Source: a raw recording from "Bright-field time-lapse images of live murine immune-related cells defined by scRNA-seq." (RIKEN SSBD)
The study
The depositors filmed single live mouse cells in bright field, then isolated each with an automated cell picker and assigned its type by single-cell RNA sequencing. One set covers three cell lines (T cell, leukemia, hematopoietic progenitor), the other primary blood CD4+ T, CD8+ T and B cells.

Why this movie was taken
It is one of many recordings in a collection pairing label-free movies with sequencing-defined cell types; it was not chosen for an event. It shows one cell of the T cell line, apparently imaged in a mixture of the three lines (inferred from the file name). Greyscale transmitted light, Nikon Ti2-E, 20x objective, one focal plane; there is no reporter, and brightness depends on optical contrast and focus. 30 frames, 1 min apart, 0 to 29 min. The field is 32 x 32 µm, enlarged 4x from 100 x 100 px (0.08 µm per pixel as shown; real sampling 0.32 µm), with fixed contrast. The crop appears re-centred on the cell, so travel cannot be read. No treatment is recorded; medium, temperature and substrate are unknown.

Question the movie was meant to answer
What do the outline, size and internal texture of a live cell of this type look like, and do they change over 29 min?

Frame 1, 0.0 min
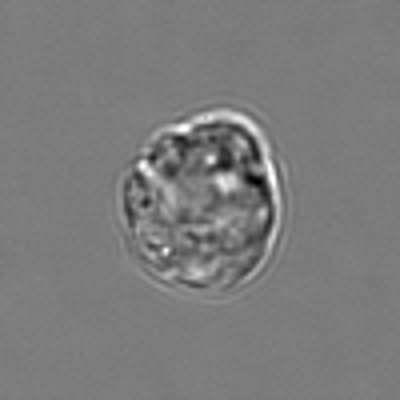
This is a single mouse T-lineage cell from a cultured line, its identity assigned by sequencing after filming. Contrast comes only from refractive index and focus, so membrane, nucleus and organelles must be inferred. In lymphoid cells generally, a large nucleus fills much of the volume, with mitochondria, vesicles and lipid droplets in the remaining cytoplasm. A thin actomyosin cortex under the membrane sets the shape: even tension keeps an unattached cell round, while local weakening or contraction produces bulges, folds or a leading edge. With no recorded stimulus, the movie tests how much shape and internal texture vary on their own over half an hour.

The cell is now intact and roughly 12–13 by 14–15 µm, much larger than a typical resting blood T cell and in keeping with a growing line. Its outline is continuous but not circular: one side bulges in a broad lobe, and next to it the surface is notched, with a bright streak running inward that is probably a membrane fold. The cortex is therefore probably under uneven tension, though one frame cannot show whether the lobe is moving. Compact granules crowd the periphery around a smoother central area, possibly nucleus, whose boundary is not resolved. No long protrusion, division furrow or cluster of apoptotic blebs is evident.

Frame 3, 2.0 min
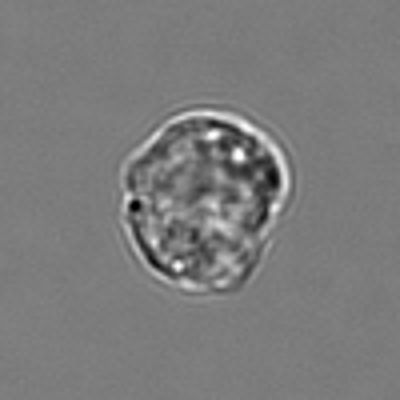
The cell is reshaping its surface within a minute, so the uneven outline at the start was a passing state. The inward streak and its notch are gone by 1 min, which suits a transient membrane fold that opened or rolled out of focus. Meanwhile a shallow indentation forms on the opposite flank and deepens by 2 min, leaving a broad shoulder beside it. The cell still measures about 13 by 15 µm, so it is probably redistributing its contents rather than swelling or shrinking. Local actomyosin contraction, with bulging where the cortex yields, would work at this speed. A loose cell could also be rolling, but simple in-plane turning fits poorly: the lobe shifts around the rim while bright granules remain in the lower-left periphery.

The granules rearrange too much between frames to follow individually, and focus alters their contrast. The centre now looks mottled, weakening the earlier suggestion that its smooth area marked the nucleus.

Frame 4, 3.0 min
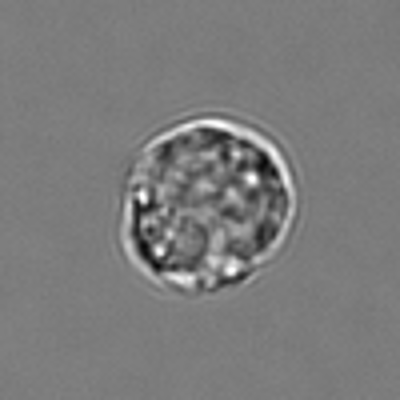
The cell is rounding up as the deep indentation on its flank shallows within a minute. Its outline is now about 13.5 by 14 µm, and only a small notch remains, farther clockwise around the rim. Cortical tension has probably evened out, letting internal pressure refill the hollow. The projected area changes too little to indicate swelling or water loss.

The contents also seem to turn: the paired bright granules beneath the broad lobe, and probably one on the opposite side, all shift clockwise by about 20–25°. That pattern suits a loosely held cell rotating, though cortical flow dragging the cytoplasm could look similar. My earlier view that in-plane turning fits poorly is therefore weakened; rotation and reshaping probably act together.

A smooth, rounded area about 2.5–3 µm across now appears near the lower-left periphery. It could be a vacuole, part of the nucleus or a surface bulge seen face-on; a focus change could equally have revealed it.

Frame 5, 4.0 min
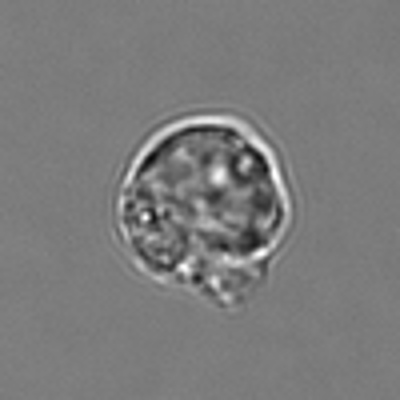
The cell has broken off its rounding and now carries an irregular projection from its lower margin, about 7 µm wide at the base and 3–4 µm long, beside last minute's notch. A bright line still separates the projection from the rounder cell body, and its edge is faint and uneven with several granules inside. A fresh pressure-driven bleb is usually smooth and clear, so a thin, actin-supported protrusion or a uropod-like tail seems more likely. Blebs in other cells grow within tens of seconds, however [PMC9337749], so one that swelled, filled and began to crumple between frames cannot be excluded. The cell could also have rolled a projection into view from above or below. Rounding was therefore only a brief pause in the reshaping, not a return to even cortical tension.

The clockwise turn of the last interval does not clearly continue. Contents on the right stay nearly in place, and those along the lower and left margins are too rearranged to give a direction, so this change is not simple whole-cell rotation. The smooth lower-left area may now be a mottled, rounded region nearer the edge, which makes a clear vacuole less likely.

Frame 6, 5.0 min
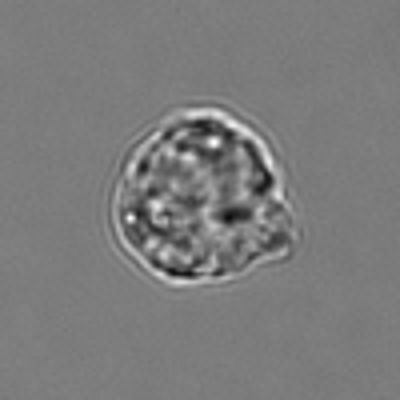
The cell has taken back or relocated its lower projection within a minute. The lower margin is now smooth and filled out, the bright line that set the projection apart is gone, and a smaller granular bump, about 4–5 µm wide and 2 µm high, stands about 50° counterclockwise around the rim. The main body still measures about 13 by 14 µm, so its contents have probably been redistributed with little volume change.

If the bump is the same projection, the interior does not settle how it moved. A bright granule near the left margin, if the same one, barely shifts around the rim, while bright granules at the upper right, if the same, move about 30° counterclockwise, closer to the bump. Partial turning, a protrusion travelling along the surface, one collapsing as another forms, and rolling out of plane all remain possible. The counterclockwise shift weakens any idea of steady clockwise rotation, and a stable uropod-like tail now looks less likely than short-lived protrusions driven by a restless actin cortex.

The interior is rearranged too, but focus may contribute, and no nuclear boundary is resolved.

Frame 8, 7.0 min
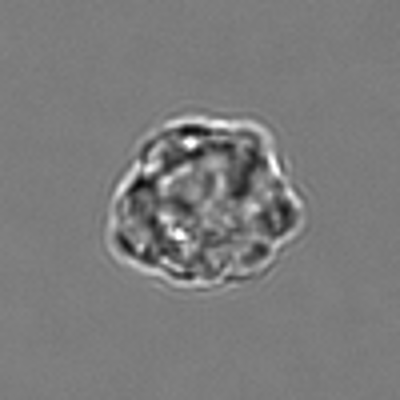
The cell is folding its whole edge into several shallow lobes, so reshaping is no longer confined to one projection. At 6 min it is still mostly rounded, with the granular bump partly drawn into the body behind a small notch. By 7 min corners and hollows lie all around the rim, and the cell measures about 13.5 by 15.5 µm. Its projected area seems little changed, so patchy actomyosin contraction, with the surface yielding between contracted zones, explains this better than shrinkage. The lobes are broad and contain granules, unlike small, clear blebs.

The bump shifts about 25° counterclockwise over two minutes, and a bright granule near the upper margin, probably the same one, shifts similarly, mostly in the last minute. The contents as a whole shift by nearly 20° in that minute, so some turning or coordinated flow probably accompanies the reshaping.

A curved dark band now borders a smoother upper-central area, possibly the edge of the nucleus, but a focus change could produce it too.

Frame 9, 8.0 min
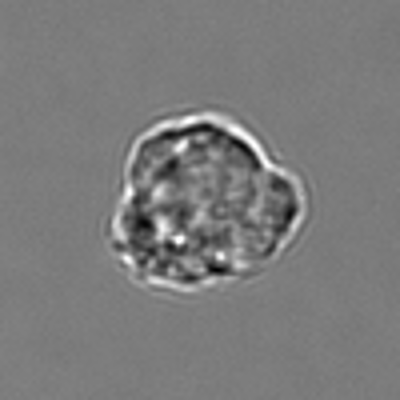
The cell is consolidating its many shallow lobes into a broader pattern. The corners along its upper edge have smoothed into one arc, and a single lobe about 7 µm wide and 2–3 µm high now projects from the right flank behind a sharp notch. The hollow below the earlier bump has filled, so that bump probably widened and merged with its neighbour. At about 14.5 by 15.5 µm, the cell may look slightly larger, but flattening or rolling could explain this without swelling.

Two bright granules, probably the same ones, and most of the contents shift together by about 5–15° counterclockwise. The cell therefore probably keeps turning slightly, but a turn this small cannot smooth the upper edge or raise the right lobe, so local cortical remodelling must do most of the work. Coarse granules now lie mostly toward the lower left, where the margin is ragged, opposite the finer-textured lobe. This could be a brief front–rear polarity, but the re-centred crop hides any migration.

The dark band I considered a possible nuclear edge is gone, weakening that reading; the finely mottled centre may still contain the nucleus.

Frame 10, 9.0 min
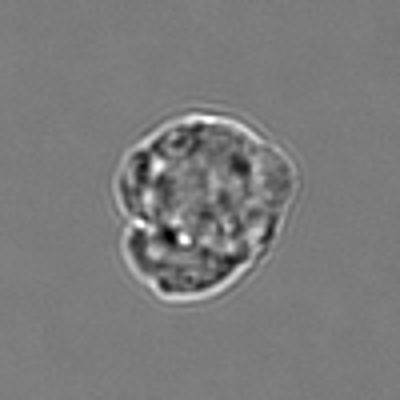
The cell is folding its left flank while its right lobe flattens, probably turning slightly as it reshapes. A shallow dip on the left has become a sharp notch with a bright streak running about 2 µm inward, probably a membrane fold like the one at the start. Below it, the ragged margin has filled out into a smooth, broad lobe. At about 14.5 by 15 µm, the cell seems to be redistributing its contents rather than changing volume.

The left notch, the right lobe and its upper notch all shift roughly 20° counterclockwise, and a bright upper-left granule, if the same one, moves similarly. The brightest lower granule moves much less, so rigid in-plane rotation cannot explain everything; rolling or cortical flow with local contraction probably contributes.

The front–rear polarity I suggested has not lasted: coarse granules no longer gather mainly at the lower left. A ring about 2.5 µm across under the upper margin could be a vesicle or an out-of-focus granule.

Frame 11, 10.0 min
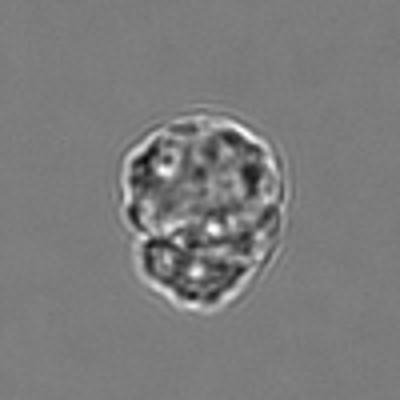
The cell is drawing in its right lobe and becoming more elongated, with a rounded main body and a narrower, granular lower end. It now measures about 13 by 15.5 µm; the slightly smaller projected area could come from thickening or rolling, without volume loss. The left notch persists, and a dark, irregular line now runs inward from it toward the opposite flank. This could be a deepening membrane fold, or a contracted actomyosin zone pinching the narrow end. A division furrow is less likely because the right side is not matched by an equal notch.

The left notch and the upper-left ring, if it is the same one, shift counterclockwise by about 12°, but a dark patch on the right moves similarly clockwise. All three shift toward the narrow end, so cortical flow or out-of-plane rolling fits better than the in-plane turning I favoured last minute. The shape recalls a uropod-bearing lymphocyte, but one frame cannot establish lasting polarity. The ring's probable persistence favours a real vesicle or granule.

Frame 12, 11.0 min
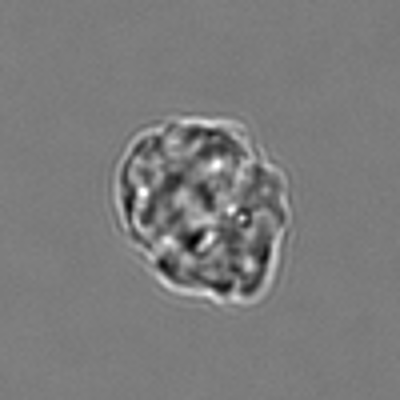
The cell keeps its two-part shape, a rounded body with a broader, lumpier end, but swings the arrangement counterclockwise as it loosens the constriction. The narrow end now points to the lower right, about 30° on. The left notch has opened into a shallow dip shifted about 20°, and the dark line crossing the cell is broken up. This suits a relaxing membrane fold or contracted band and makes a division furrow still less likely.

A deep notch at the upper right, beside a granular lobe about 5 µm wide, may be last minute's faint right-hand crease turned and deepened. If the bright granules in the upper left and lower end are the same ones, they move about 40° the same way, so whole-cell turning is more likely than my last note allowed. The unequal shifts show that the cortex also remodels locally.

A compact, bright-centred ring about 1.5 µm across is newly visible at the base of the lobe, probably a vesicle or lipid droplet brought into focus.

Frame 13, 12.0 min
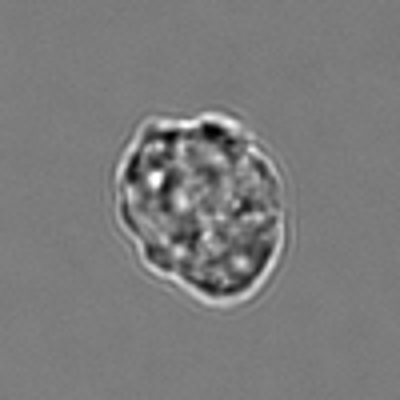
The cell is drawing its granular right lobe back into the main body, so the two-part shape is breaking down. The deep notch above the lobe is now a slight break in an otherwise continuous arc, and the lower end has rounded into one smooth curve. The cell still measures about 13.5 by 15.5 µm, so it is probably redistributing its contents rather than swelling. Tension has not evened out everywhere: the upper margin now has a corner and a shallow dip between two low bumps, and a small granular bulge sits between two dents at the lower left.

The turning I favoured last minute does not clearly continue. A bright left-hand granule, if the same one, moves about 20° clockwise, the lower-right granule barely moves, and the remnant of the notch shifts slightly counterclockwise. Local cortical contraction and relaxation, perhaps with rolling, fits this interval better. The compact ring is no longer recognisable; it has probably moved out of focus, so its identity stays open.

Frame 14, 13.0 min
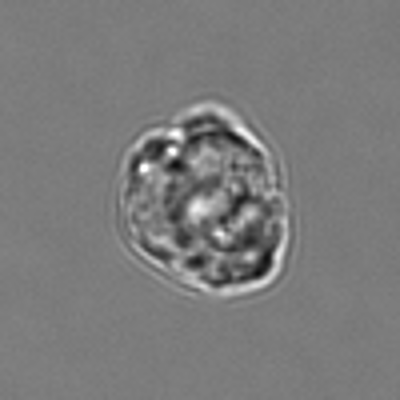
The cell is pushing a new cap-like protrusion out of its upper margin, about 7 µm wide and 2 µm high, next to the former shallow dip, now a sharp notch with a bright spot at its mouth. A dark arc beneath the cap continues the curve of the main body, and the cap holds few obvious granules. Pressure lifting membrane off a locally weakened cortex could leave such an arc, so a broad bleb is more plausible here than for the granular lobes seen earlier. A thin actin-driven protrusion, or a fold rolled into view, remains possible.

Elsewhere, the lower-left bulge has smoothed out, and the cell still measures about 13 by 15 µm, so this probably redistributes its contents without swelling. The notch and lower-right granule shift only about 10° counterclockwise, so rotation alone cannot make the cap.

The interior now shows a bright central patch with coarser dark bands; a change in focus or rolling could explain this, and the nucleus remains unresolved.

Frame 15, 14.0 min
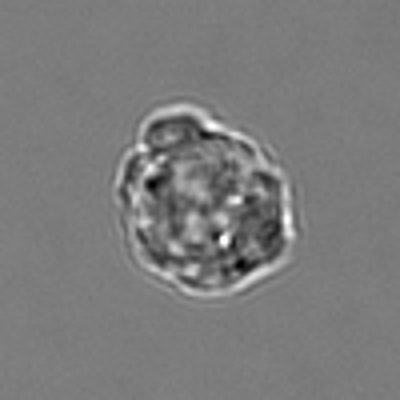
The cell keeps its cap for another minute but remodels it into a narrower, steeper lobe, about 5.5 µm wide and 2–3 µm high, with sharp shoulders at its base. It now holds faint mottled material, so cytoplasm has probably entered it. A bleb that filled after its membrane lifted would fit, but the contents and persistence leave an actin-supported protrusion or a pinched cortical lobe about as likely. My preference for a bleb is therefore weaker.

The cell also seems to turn. The notch beside the cap, the small break on the right flank, the lower-right corner and the dark patch with bright granules near the upper left all shift counterclockwise by roughly 20–30°. This broad agreement favours whole-cell turning more than the previous interval did, although the inner granules cannot be matched reliably.

The bright central patch has given way to scattered spots, so it was probably a focus or rolling effect rather than a stable nuclear feature. The size, about 14 by 15 µm, gives no clear sign of swelling.

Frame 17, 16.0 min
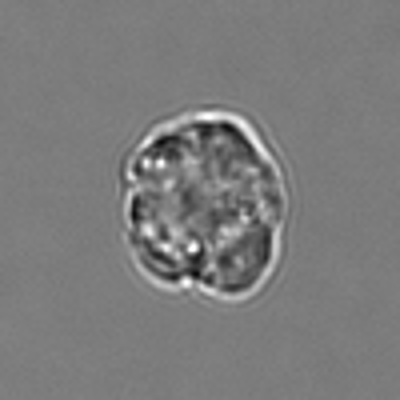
The cell has absorbed its cap within a minute while pushing out a new lobe on its right flank, so protrusion has shifted to another part of the surface. The lobe is about 7 µm across its base at 15 min and about 8 µm at 16 min, bounded by notches with a bright spot in the lower one. Its finely mottled interior contrasts with the granular body, so cytoplasm has probably entered while larger organelles stayed behind. Local cortical yielding between contracted zones would explain this better than a fresh, clear bleb.

The lobe, both its notches and the brightest lower granule, if the same one, all shift clockwise by roughly 35–40° in the second minute, after almost no turning in the first. The upper-left contents, including a bright granule there, hardly follow. The cell is therefore not turning as a rigid body: the lobe and neighbouring cytoplasm probably slide or roll around one side, by cortical flow or out-of-plane rolling, while the opposite side stays put.

A small new notch on the left suggests continuing uneven tension. At about 12.5 by 15 µm, the cell shows no clear swelling.

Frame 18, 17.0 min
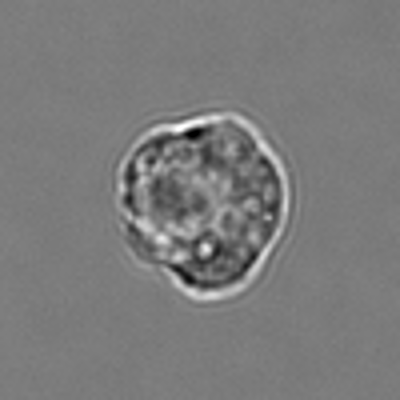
The cell is merging its right-hand lobe back into the main body while the surface folds elsewhere. The notch above the lobe has disappeared into a nearly straight flank, and the bright lower granule now lies within the lobe's base, with ring-like bodies, possibly vesicles, above it. The outer part of the lobe stays finely mottled, so whatever held larger organelles back has given way at the base but not yet near the tip. A shallow dent has formed on the upper margin, and a thin, faint-edged flap lies along the lower left, outside a bright line that probably marks a membrane fold or the edge of the rounder body. At about 13.5 by 15 µm, the cell shows no clear swelling.

The lower notch shifts roughly 20° clockwise, but the brightest lower granule, if the same one, moves about 15° the other way. Local cortical contraction and relaxation, perhaps with rolling, therefore fits better than continued turning.

The paired upper-left granules are no longer recognisable; rolling or a focus change could explain this and the ring-like bodies.

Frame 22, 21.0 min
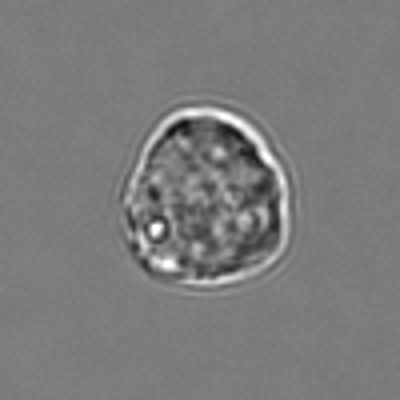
The cell builds a new lobe from its upper surface and spreads it into a broad dome. At 18 min it is rounder; by 19 min the lower notch has smoothed out and a dark, curved fold lies beside a notch at the upper left. The lobe next to this notch is about 6 µm wide, then 8 µm at 20 min and roughly 10 µm now. Between 19 and 20 min its left edge moves counterclockwise while the contents hardly turn, so cortex yielding between contracted zones, with granular cytoplasm flowing in, explains the first widening. In the last minute its right edge moves clockwise, but the contents and a bright lower-left granule also shift about 25° that way, so turning accounts for much of that step and yielding for only the rest. At about 13 by 14 µm, the cell shows no clear swelling.

The ragged, faint-edged lower-left margin recurs throughout, so last interval's flap may be a longer-lived surface specialisation, or an edge repeatedly out of focus. The bright, dark-rimmed granule is followed from 19 min, suggesting a real lipid droplet or vesicle. The ring-like bodies on the right cannot be followed, and the nucleus remains unresolved.

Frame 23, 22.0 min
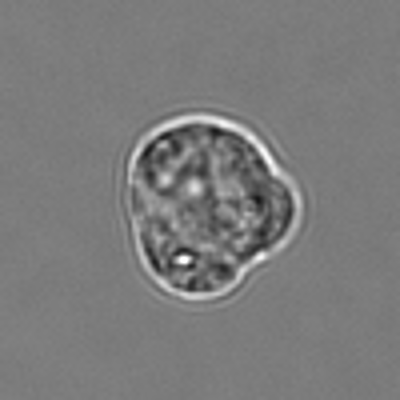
The cell is pushing its right flank out into a new lobe while its lower end fills into a smooth, rounded bulge, with a dent separating the two. The lobe is about 7 µm wide and 2–2.5 µm high, and a dark arc at its base roughly continues the curve of the main body. A bleb lifting from locally weakened cortex would leave such an arc, but faint mottling shows the lobe is not clear, so cytoplasm may already have entered. The cell spans about 14 by 15 µm, slightly more than before; flattening or rolling could explain this without swelling.

The upper-right notch and the contents beside it barely move, so the lobe is probably new local yielding rather than an older one turned into view. Elsewhere the contents do move: the bright lower granule, probably the same dark-rimmed body followed before, travels about 35° counterclockwise, or roughly 3 µm, and material along the left flank probably follows. Flow of cortex and cytoplasm toward the lower end, or partial rolling, fits this better than rigid turning.

The ragged lower-left margin is now a continuous edge, which weakens my suggestion of a longer-lived surface specialisation; rolling or a focus change may have hidden it.

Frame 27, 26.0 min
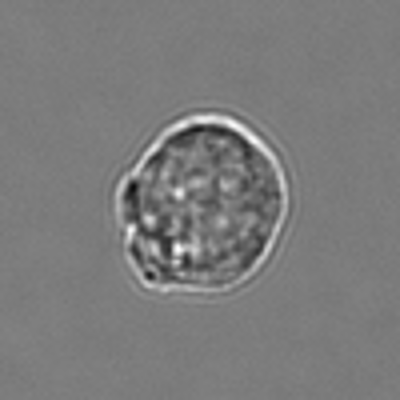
The cell first sharpens its right lobe into a point, then withdraws it and gathers its irregular surface on the opposite side. At 23 min the lobe has become a corner with a nearly straight flank below; by 24 min the point is gone and a broad dome stands between notches above. A new dent on the right at 25 min fills within a minute, leaving the body smooth there while small, granular bulges crowd the lower left. This suits shifting cortical tension, and the return of that margin leaves a recurring surface specialisation possible. At about 13.5 by 14.5 µm, the cell shows no clear swelling.

A ring about 2 µm across with a bright neighbour stays put at 23–24 min as the corner retracts, so local remodelling fits better than turning. By 25 min the pair, if the same, shifts counterclockwise with the upper-left notch, and most of the contents follow by about 20°. At 26 min the contents swing back clockwise by about 30°. The cell therefore probably rocks one way and then the other in these two minutes rather than rotating steadily. The ring is probably a vesicle, though it is not identifiable at 26 min.

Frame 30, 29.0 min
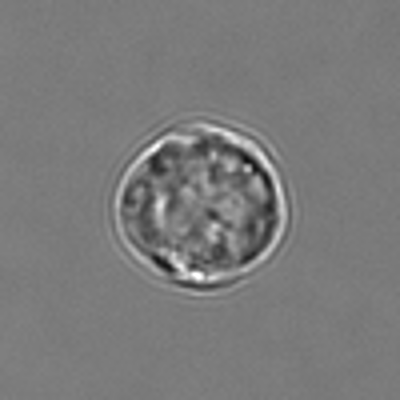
The cell gathers in its lower-left bulges and rounds up, though its surface still folds. At 27 min it becomes egg-shaped: the left margin sharpens to a corner, and a faint-edged flap borders the right flank. A dark spot and a bright granule at the lower left hold their places, so local cortical contraction fits that step better than turning. By 28 min those bulges have merged into the body and shallow dents have opened elsewhere; by 29 min most have filled, leaving a step on the upper margin and a bright fold below. In this last minute much of the contents shifts about 20° counterclockwise, so some turning probably accompanies the rounding. The smoothed margin weakens my idea of a lasting surface specialisation.

A bright-centred ring, about 2.5–3 µm across, appears only at 28 min, perhaps a vesicle passing through focus.

At about 13 by 13.5 µm, the cell ends near its starting size. Its projected area falls by roughly a tenth from 26 min, as drawing in flattened or lobed edges would do without loss of volume. Throughout the movie its outline and apparent texture change within minutes, without visible division, lasting polarity or overt apoptosis, suggesting a restless actomyosin cortex.

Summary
This T-lineage cell keeps its shape through a balance between internal pressure and, probably, an actomyosin cortex under the membrane. Where the cortex contracts, the surface would fold; where it yields, cytoplasm would bulge out. Neither actin nor myosin is labelled, so this mechanism is inferred.

The cell starts lobed, with an inward fold that is gone by 1 min. It partly rounds at 3 min, extends a granular projection at 4 min, and is folded around most of its rim by 7 min. It takes on a two-part shape at 10–11 min, which breaks down by 12 min. A cap rises at 13–14 min and is absorbed at 15 min as a right-hand lobe forms, itself merging back by 17 min. A dome spreads over the upper surface by 21 min, and further lobes come and go until the cell is nearly round at 29 min. In some minutes the contents turn together by about 10–35°, in either direction; in others they stay put while the rim changes, so local remodelling must act too. No division or overt apoptosis is visible.

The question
The movie answers the question partly. Outline change is clear: compare the lobed cell at 0 min, the many-cornered rim at 7 min, the notched lobe at 11 min, the faint-edged flap at 17 min and the near-round cell at 29 min. Size is fairly clear in projection: the cell spans about 12–16.5 µm. Its projected area rises by roughly a tenth to a fifth over the first 8 min, dips near 18–21 min, recovers, and returns to about the starting value by 29 min. One focal plane cannot say whether flattening, protrusion or volume causes this. Texture is granular or mottled and varies between frames, yet focus and rolling may cause much of that variation. The nucleus is never resolved. Two other recordings of the same line also show large, rounded, mottled cells whose outlines dent and bulge within minutes, whereas a recorded leukemia-line cell is smaller and elongated, with a ragged tail. These few cells cannot establish what is typical of each line.

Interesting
Some lobes look finer-textured than the body, notably at 15 min. By 17 min a granule lies in that lobe's base while its outer part stays fine. The cortex may briefly hold back larger organelles as a bleb fills. I am moderately sure of the texture difference, less of its cause. Blebs grow within tens of seconds [PMC9337749], and blebs in T cells regain F-actin about a second after the membrane lifts [PMC7028084], so one-minute sampling cannot separate a filled bleb from an actin-driven protrusion. Membrane and F-actin labels filmed every second, with myosin inhibition, would help; lowering Arp2/3 would be harder to read, because partial loss of Arp3 itself makes T cells bleb [PMC7028084].

The contents turn clockwise at 3 min, counterclockwise at 7–8 and 14 min, clockwise at 21 min, then probably counterclockwise at 25 min and clockwise again at 26 min. At 16 min one side moves clockwise while the other stays. A weakly attached cell may be rocking, or cortical flow may be dragging its contents. Confidence is moderate that the contents shift, low for the cause. Surface beads, a nuclear dye and fast z-stacks would distinguish these.

A faint, ragged lower-left margin recurs at 17–21 and 26 min. It could be a uropod-like patch, a contact site or an out-of-focus edge. The rim stays brightest on the opposite, upper-right side in most frames even while the contents turn, which favours contact, tilt or optics over a patch carried by the cell. Confidence is low. Uropod markers (ezrin, CD44), adhesion imaging and z-stacks would test it.

